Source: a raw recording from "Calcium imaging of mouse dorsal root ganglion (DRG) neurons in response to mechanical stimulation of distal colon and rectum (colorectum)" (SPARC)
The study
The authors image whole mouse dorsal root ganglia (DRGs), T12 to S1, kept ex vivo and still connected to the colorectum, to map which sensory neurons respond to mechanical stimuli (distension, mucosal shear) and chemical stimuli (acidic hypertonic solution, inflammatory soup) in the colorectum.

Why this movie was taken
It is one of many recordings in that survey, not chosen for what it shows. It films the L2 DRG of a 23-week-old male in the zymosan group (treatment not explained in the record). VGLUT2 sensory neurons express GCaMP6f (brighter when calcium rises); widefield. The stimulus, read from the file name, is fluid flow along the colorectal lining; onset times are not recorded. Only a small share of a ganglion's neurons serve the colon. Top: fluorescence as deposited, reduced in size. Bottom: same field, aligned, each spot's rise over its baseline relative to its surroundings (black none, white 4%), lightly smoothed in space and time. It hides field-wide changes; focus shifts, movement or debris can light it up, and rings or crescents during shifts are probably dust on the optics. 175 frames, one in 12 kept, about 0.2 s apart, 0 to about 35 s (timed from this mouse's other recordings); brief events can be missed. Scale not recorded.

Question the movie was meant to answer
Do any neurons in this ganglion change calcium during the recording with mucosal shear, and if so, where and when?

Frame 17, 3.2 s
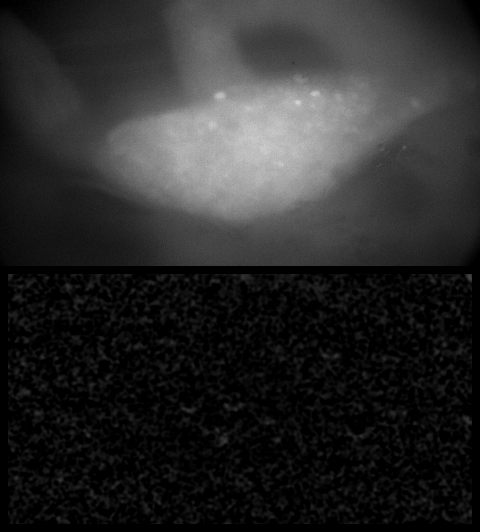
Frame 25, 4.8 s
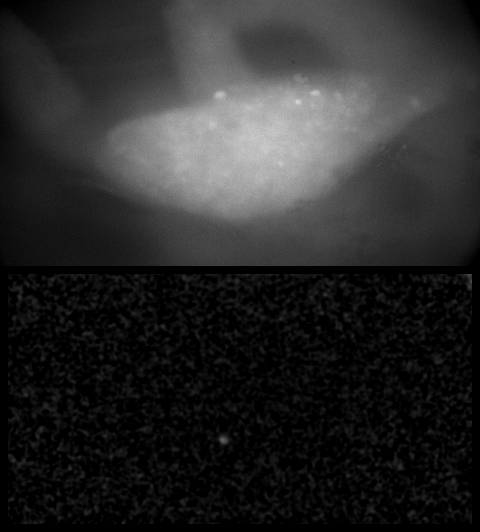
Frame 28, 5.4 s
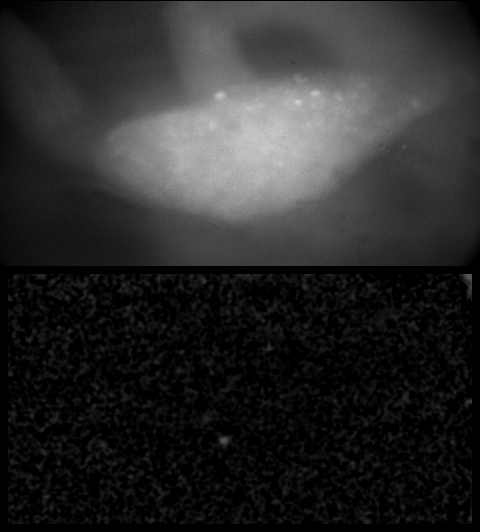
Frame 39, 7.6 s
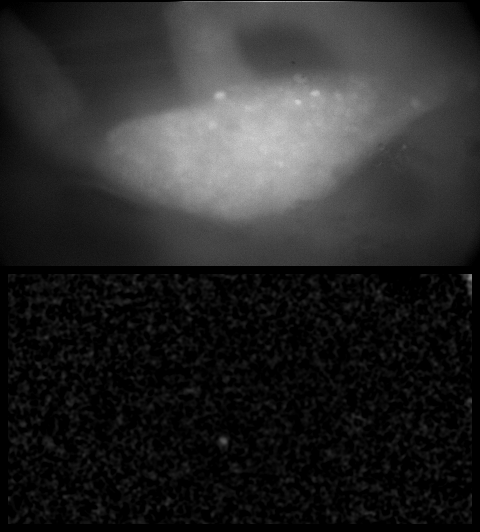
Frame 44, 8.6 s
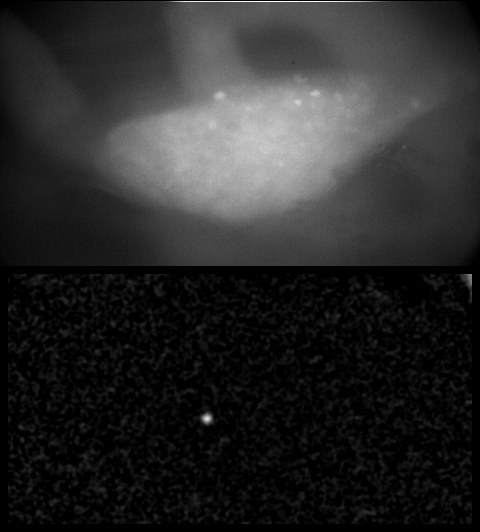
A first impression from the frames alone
Second neuron may be suppressed by flow: active before it, silent through most of it, active again after it. Seen: this soma starts loading at about 2.8 s, before the tissue shift that probably marks flow onset. It holds a plateau to about 8 s and then shows no clear rise for about 20 s. It reappears at about 28.4 to 29 s, roughly 2 s after the tissue starts back, and again at about 34.2 s. The notes used this only to argue that shear did not trigger the cell. The complementary reading is that flow silenced ongoing firing, which then rebounded. A survey that scores only increases would miss such a cell. Inference: possible causes are changed wall tension, cooling or washout of a tonic drive, after-hyperpolarisation following the first bout, or depression by active neighbours. Against it: firing outlasted the shift by about 3 s, an earlier note left a raw residue of about 1% near 12 s, and three bouts could be spaced this way by chance.

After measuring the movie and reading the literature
Sensory neuron weakens, is not silenced, during flow
A sensory neuron thought to be switched off by fluid flow along the bowel kept a weaker, fluctuating calcium signal through most of the flow, and one recording cannot show whether the flow weakened it or it simply bursts irregularly.

The tests that would settle whether flow silences this neuron, repeated flow trials and recordings without stimulus, cannot be run: this is one cell in one flow trial. What can be tested is whether it was silent, and it was not.

The neuron is real; its soma lights up in raw frames in three of three strong bouts. Tissue jitter places flow at about 4.8 to 26.9 s, and two of two other shear movies agree. Strong bouts occur at 3.0-8.6, 28.7-31.7 and from 34.3 s, so the 20 s without a strong bout is confirmed. Between them, however, calcium stays at a middle level, roughly 1.1-1.4% above floor against 2.9% in the first bout, at 9-12, 13-17.5 and 20-22.6 s. None of 120 dummy sites does this, nor do 32 sites placed beside active neighbours. Jitter-matched images within flow show the soma lit in all three windows. Exact size depends on the fitted spot width, about twofold; the ordering does not. The longest stretch at floor is 4.6 s. The processed panel hides the middle level because it clips at zero above the true floor.

Average calcium does not differ inside and outside flow (p = 0.41), nor does the strong state (p = 0.33). Against my reading, a window delayed by about 4 s, chosen after seeing the trace, gives p = 0.029. A delayed partial weakening therefore remains possible.

The distension movie contains the same cell. In frames with near-zero displacement it is active before the first step, after it, and strongly from about 1 s after the last. Larger drops during the high steps cannot be used, since dummy sites drop as much. Across both movies, three of five stimulus ends are followed by a clear rise, one by a marginal rise and one by none. That is a weak lead for an off-response or a cell following wall contraction; activity before any stimulus speaks against it as a full account.

One neuron in another mouse's shear movie also waxes and wanes in raw frames, though its quiet spell lasts about 8 s, not 20. I favour irregular, graded ongoing activity. That the middle level is low-rate firing, and what drives it, is untested.

The source paper classes cells by fast rises; the parts read mention no inhibited or off cells, so the first reader is right that such cells could be missed. The nearest paper opened, a bladder preprint, already notes occasional constitutively firing afferents inhibited by noxious stimuli. Flow in the colorectum would be the new part, and it is not established here.

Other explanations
1. Delayed partial weakening by flow, with rebound (about 20%). For: 1 of 1 flow trial has no strong bout from 8.6 to 28.7 s, next bout 1.8 s after flow ends; lagged-window p = 0.029. Against: the lag was chosen after seeing the data; flow-window p = 0.41 and 0.33; N2 re-rises during flow; bout 1 continues into flow.
2. Off-response or following of wall contraction (about 10%). For: rise after flow end and after the distension steps taken as 15 and 60 mmHg. Count over 5 stimulus ends: 3 clear (flow, 15, 60), 1 marginal (30 mmHg: +0.37%, dummy max 0.34%), 1 none (45 mmHg, within its 1.5 s gap). Against: bout 1 in the flow movie, and +0.6% in the distension movie, precede any stimulus. No wall pressure trace exists.
3. Dust, motion, neighbour light or processing (under 5% for the bouts). Jitter matching, 120 dummy sites and 32 sites beside active cells argue against it. The apparent total silence is largely a display effect: the panel clips at zero above the cell's true floor.

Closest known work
Nearest: PMC13254814 (opened), bladder afferent preprint. It says a fourth class with constitutive firing inhibited by noxious stimuli was occasionally observed and not studied further. Same: ongoing visceral afferent activity lowered by a mechanical stimulus. Differs: bladder, nerve spikes, noxious stimuli. Left as new, if real: colorectal flow and an L2 soma; not established here.
PMC11017743 (opened): spontaneous DRG calcium activity in inflamed mice, true baseline shown by lidocaine. Same: ongoing activity and the baseline problem. Differs: paw and joint, GCaMP6s.
PMC6513768 (opened): same preparation and stimuli, excitatory classes only in the passages read.
PMC3791392 (opened): ongoing calcium discharge in colonic afferent endings under held stretch; no suppression in the passages read.
PMC6288476 (opened): review; keyword search returned only reference entries.

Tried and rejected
First traces used coordinates 6 px off; corrected from raw difference images. Phase correlation under-read the jitter and was replaced. N2 drops during the 45 and 60 mmHg plateaus looked like strong inhibition but are not usable: dummy sites under large displacement reach -2.5 and -3.1%. Peak counting did not separate N2 from dummy sites (2 peaks against 1.55 on average), so the middle level rests on window means. Exact sizes were dropped as a claim because they vary about twofold with template width. The T13 shear movie of another mouse has one cell that switches on at 33.3 s, about 7 s after flow; single and late, not counted as rebound.
Could the data handling have produced it? Only 1 frame in 12 is kept, reduced in size and 8-bit, so brief events during flow may be missed; this can hide firing but not create the middle level. The deposited movie is already motion-corrected, so dust moves in it; matching and dummy sites address that. Widefield light from other depths cannot be excluded as part of the signal.

